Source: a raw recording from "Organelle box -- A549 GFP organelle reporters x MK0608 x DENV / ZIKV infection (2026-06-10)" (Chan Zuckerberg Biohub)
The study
Live A549 human lung adenocarcinoma cells carry one GFP organelle marker and one mCherry virus reporter. Wells are uninfected or infected with dengue or Zika virus, with the viral replication inhibitor MK-0608 or its solvent DMSO. With this marker, the listed conditions are dengue-infected or uninfected, each with drug or DMSO.

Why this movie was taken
It is one of 11 fields of the dengue-infected, DMSO (vehicle) well C3; fields may overlap and are not independent replicates. Top left: GFP-G3BP1, a stress granule marker. Top right: label-free phase, one plane. Bottom left: mCherry pAL40, a dengue infection sensor; by general knowledge, such sensors are anchored in the endoplasmic reticulum and designed to enter the nucleus when cut by the viral protease. Bottom right: merge, GFP green, mCherry magenta. Four frames, at 0, 6, 12 and 18 h after the first; filming began a few hours after virus was added, dose not given. 0.352 µm per pixel. GFP is a maximum projection that may not span the cells' depth. Fluorescence is shown reduced, at gamma 0.7 and fixed contrast; bright parts can saturate. Bleaching, drift and focus are uncorrected, and cells can move, divide or detach unseen between frames.

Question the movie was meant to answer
How do G3BP1 distribution, the sensor signal and the cells' appearance compare over 18 h in this condition, if they change at all?

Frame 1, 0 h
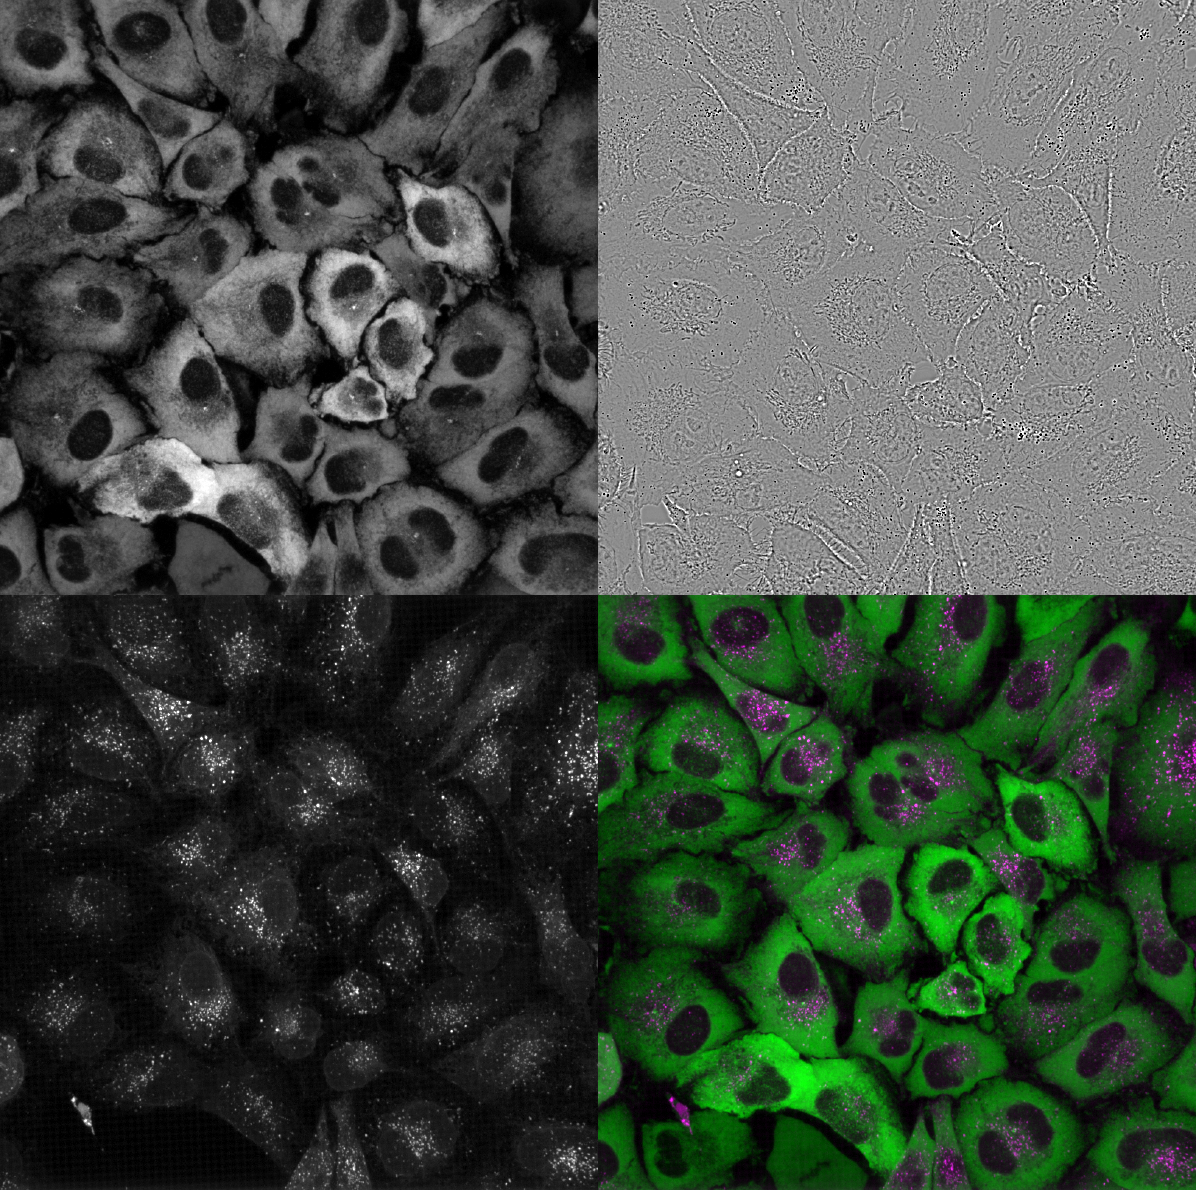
These A549 lung epithelial cells have been exposed to dengue virus, with only the drug's solvent present, so replication is not blocked. Dengue's RNA genome is translated at the endoplasmic reticulum (ER) and copied on remodelled ER membranes. G3BP1 is an RNA-binding protein that stays dispersed in unstressed cytoplasm; when translation initiation stalls and free mRNA accumulates, it condenses with that RNA into stress granules. In other studies flaviviruses often limit this response. The sensor should report infection by moving from ER to nucleus once the viral protease cuts it, so the experiment can ask whether cells showing protease activity also assemble granules.

At this point the cells look largely unstressed. G3BP1 fills the cytoplasm and is mostly excluded from nuclei, with only one or a few tiny juxtanuclear specks in some cells. Uninfected cells carry the same specks, so they are not a stress granule response. G3BP1 level varies between neighbours, probably reflecting expression. The sensor still looks largely uncut: a faint reticular haze and thin rims around nuclei fit reporter anchored in the ER and nuclear envelope, while brighter perinuclear puncta may be lysosomes or aggregated reporter. Nuclei are only faintly visible and none is strongly filled, much as in uninfected cells, so protease activity is not evident. That does not exclude early infection. Cells are spread and adherent, and one at the lower edge excludes G3BP1 from a bar resembling a metaphase plate, suggesting that division continues.

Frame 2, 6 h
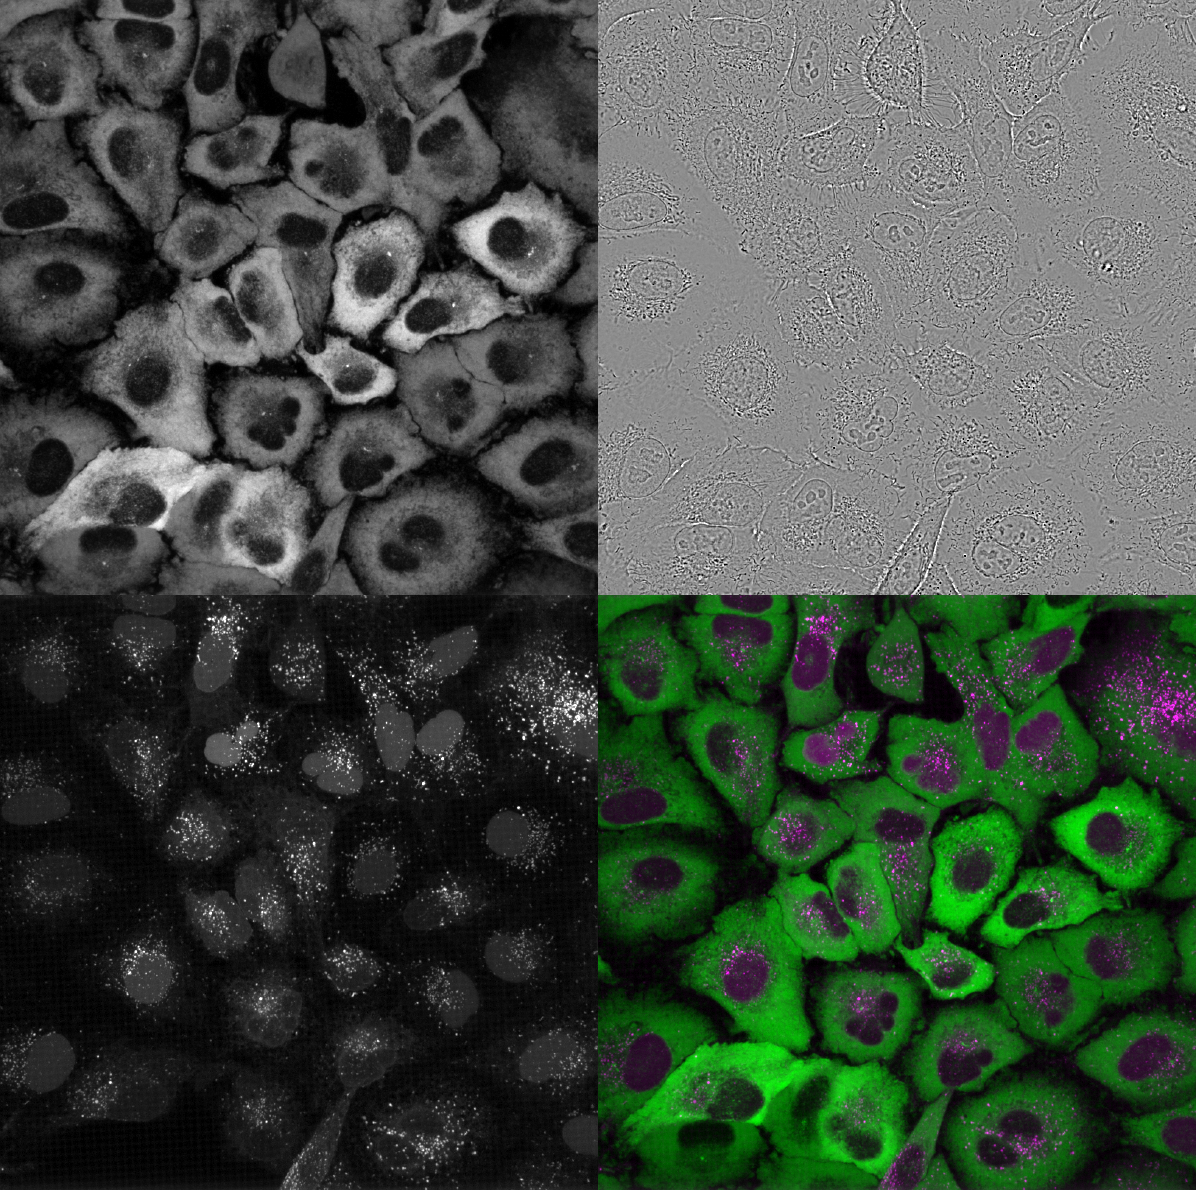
The dengue protease has probably become active in many of these cells: sensor signal now fills their nuclei, most strongly in several toward the upper part of the field, where at first nuclei were only faint. This fits NS2B-NS3 protease, made from newly translated viral polyprotein, cutting the reporter free of the ER so it can enter the nucleus. A comparable ER-anchored dengue reporter began entering nuclei about 8 h after infection in other work (PMC9640912). Nuclear levels differ between neighbours, perhaps through infection timing or reporter expression, and some cells still show only ER haze and nuclear rims. The perinuclear puncta persist, so they are probably not the releasable pool. Uninfected cells imaged the same way do not fill their nuclei, which argues against leakage or focus as the main cause.

G3BP1 remains dispersed even where nuclei are sensor-filled, with only the same sparse specks, so no stress granule response accompanies the sensor change at this sampling. The cells stay spread and have rearranged. One cell near the upper edge has drawn in, leaving retraction fibres, and its G3BP1 pervades the cell without a clear nuclear outline; it is probably in mitosis, so division continues in the exposed culture. Cells with low G3BP1 and very little sensor lie where the earlier metaphase cell was and may include its daughters; with so little reporter, they cannot be judged uninfected.

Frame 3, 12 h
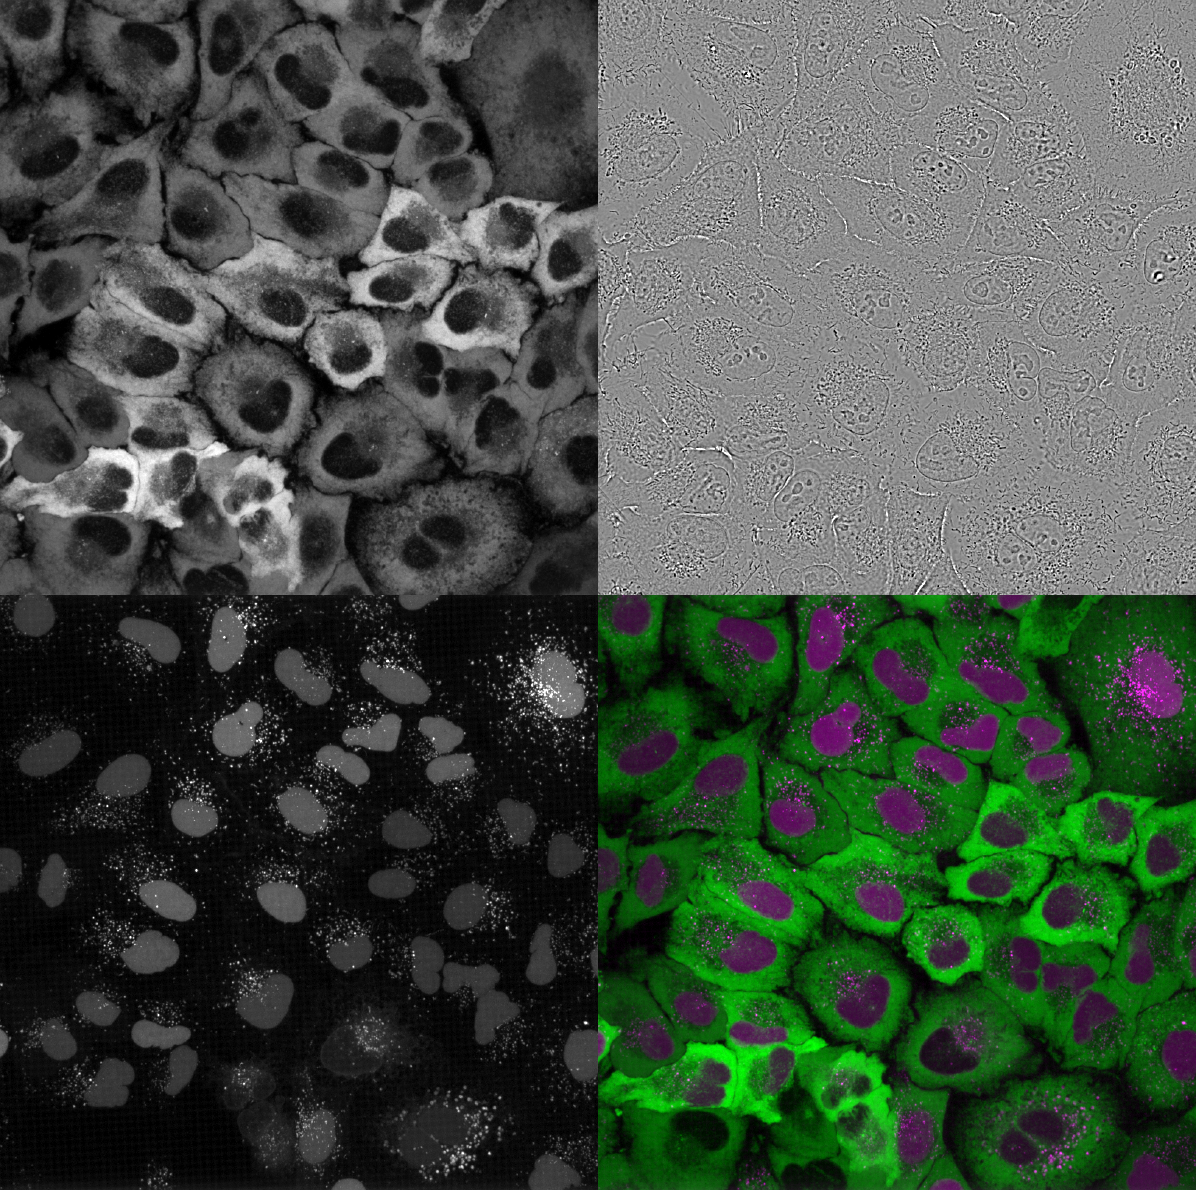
Protease activity has probably spread through most of this population: nearly every nucleus with detectable reporter now holds released sensor, more evenly and with sharper edges than at 6 h, while the cytoplasm between puncta is darker. The field's median sensor signal is about half its starting value, whereas it does not fall in uninfected cells, so bleaching is an unlikely cause. This fits continued cleavage emptying the ER-anchored pool as viral polyprotein accumulates. The large cell at the upper right, whose nucleus was already partly filled at 6 h, is now roughly three times brighter there. Release is not universal: near the lower edge, one large cell and a pair with abundant G3BP1 keep their sensor as ER haze and thin nuclear rims, from late infection, no infection or resistance. The large binucleate cell beside them is only beginning to fill its nuclei, and a few cells at the lower left carry almost no reporter and cannot be scored.

G3BP1 still stays dispersed, with only sparse specks. Dengue may be suppressing granule assembly, or the cells may never have triggered it; short-lived granules between frames would be missed. Several cells have indented nuclei beside a zone poorer in G3BP1, but uninfected cells show this too, so it is no sign of infection by itself. The binucleate cell's cytoplasm is more coarsely mottled, possibly by vacuoles or lipid droplets. More, smaller cells occupy the field, through division or migration, without widespread rounding or loss.

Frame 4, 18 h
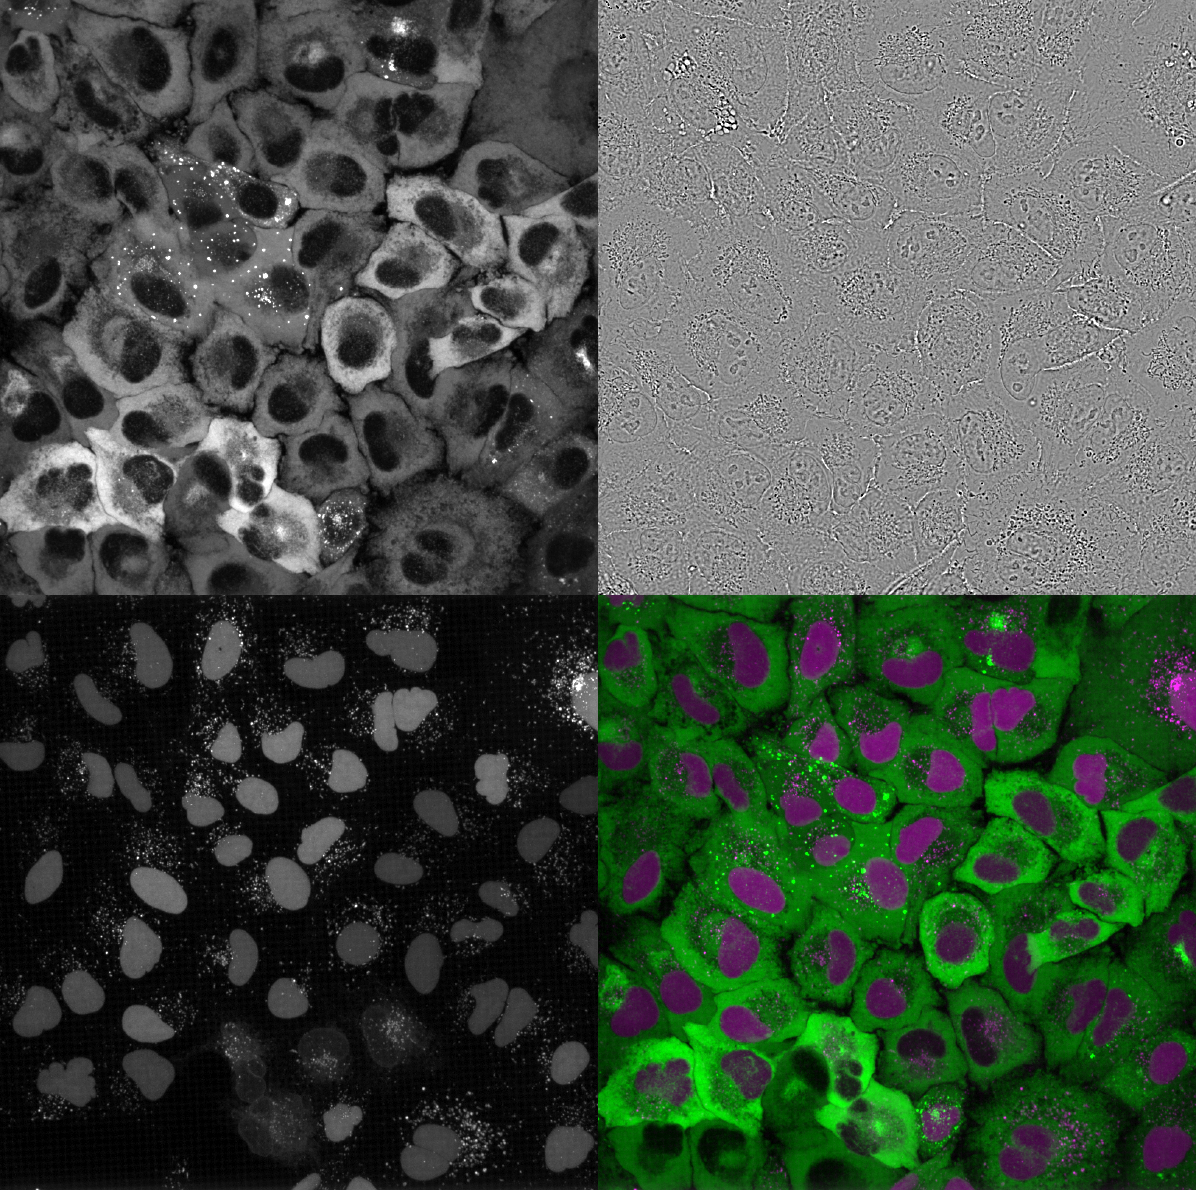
A minority of the infected cells have now condensed G3BP1 into bright cytoplasmic foci, probably stress granules: bright G3BP1 spots rise about fourfold over the earlier frames. They appear in a contiguous patch of cells left of centre, a small cell near the lower edge and, more sparsely, a few others; all these cells have sensor-filled nuclei. In A549 cells infected with dengue 4, PKR drives eIF2α phosphorylation after 12 h, peaking near 24 h (PMC10653888). That would stall translation and free mRNA to condense with G3BP1, and may be happening here. Most sensor-filled neighbours keep G3BP1 dispersed, so protease activity alone does not predict granules. Dengue suppression may be incomplete, or granules may come and go between frames. The clumped juxtanuclear G3BP1 in a cell at the upper edge could instead be aggregate. Several other cells hold a diffuse G3BP1-rich body beside the nucleus; because these include a cell with almost no reporter and one still retaining it, this change is not tied to visible sensor release.

The binucleate cell's nuclei, faint at 12 h, have now filled with sensor, favouring later infection over low expression. Four cells beside it still hold sensor in ER haze and nuclear rims, with nuclei as dim as at the start and no scattered granules, so release is not universal. Two of them lie where a single retaining cell lay at 12 h and may be its daughters. The monolayer remains spread, though a cell at the upper left has vesicle clusters at both ends, with matching round gaps in its G3BP1, suggesting vacuolation.

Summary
Dengue translates its polyprotein at the ER, where NS2B-NS3 protease matures it and replication membranes form. Protease cleavage should free the sensor to enter nuclei, while G3BP1 condenses with untranslated mRNA if translation initiation stalls. At 0 h, sensor lay in ER haze, nuclear rims and puncta, G3BP1 was dispersed and one cell appeared to be in metaphase. By 6 h, many nuclei had gained sensor to differing degrees, and another cell was probably dividing; by 12 h most were filled and the field's median sensor signal had halved, consistent with progressive cleavage emptying the ER. G3BP1 stayed dispersed apart from sparse specks, which uninfected cells also have. At 18 h, a minority of sensor-positive cells held bright G3BP1 foci, probably stress granules, mainly in one patch left of centre. The binucleate cell near the lower edge had filled its nuclei, while four neighbours still retained sensor in the ER. Most cells remained spread and attached. Granule assembly therefore followed the main sensor change by hours in the cells sampled, with its trigger unknown.

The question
This movie, with its controls, answers much of it. Sensor entered many nuclei by 6 h and most by 12 h, whereas conspicuous G3BP1 foci appeared only at 18 h and in a minority of cells; another field of this well already had them by 12 h. Cells became more numerous, and a few changed cytoplasmic texture, without widespread rounding or loss. Fields from two uninfected wells, one with DMSO and one with drug, showed neither nuclear filling nor granules over 18 h, so both changes go with virus exposure. In one dengue field given MK-0608, sensor entry was later but still reached many nuclei by 18 h, and no granules were seen. The foci-bearing cells had sensor-filled nuclei, but most sensor-filled cells lacked foci, so protease activity alone does not predict granules; more advanced replication may be needed. Six-hour sampling could miss transient granules, few wells were compared, and active granule suppression, reported in dengue-infected Huh7 cells (PMC5225315), was not tested.

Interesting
1. In the lower part of the granule-bearing patch at 18 h, several nuclei share cytoplasm with poorly visible borders. At 12 h, cells near this position had distinct borders and differed more than twofold in G3BP1; the shared cytoplasm is now intermediate. These could be overlapping neighbours sharing a stress state, or fused cells mixing contents. The clustering is clear; fusion is speculative. Faster imaging with a membrane marker, plus photobleaching across the presumed borders, would distinguish these.

2. Several cells at 18 h hold a diffuse G3BP1-rich body beside the nucleus, unlike scattered granules, including a cell with almost no reporter and one that retains it in the ER. It could be early infection the sensor misses, a response to neighbours, or protein aggregate; confidence is low. Double-stranded RNA and NS3 staining with a second granule marker such as eIF3B would test this.

3. A small group near the lower edge still holds sensor in the ER at 18 h, among sensor-filled neighbours, and probably divided between 12 and 18 h. These cells may be uninfected, late-infected or resistant relatives; retention is clear, the cause is not. Longer lineage tracking followed by NS3 and interferon-response staining would separate these.

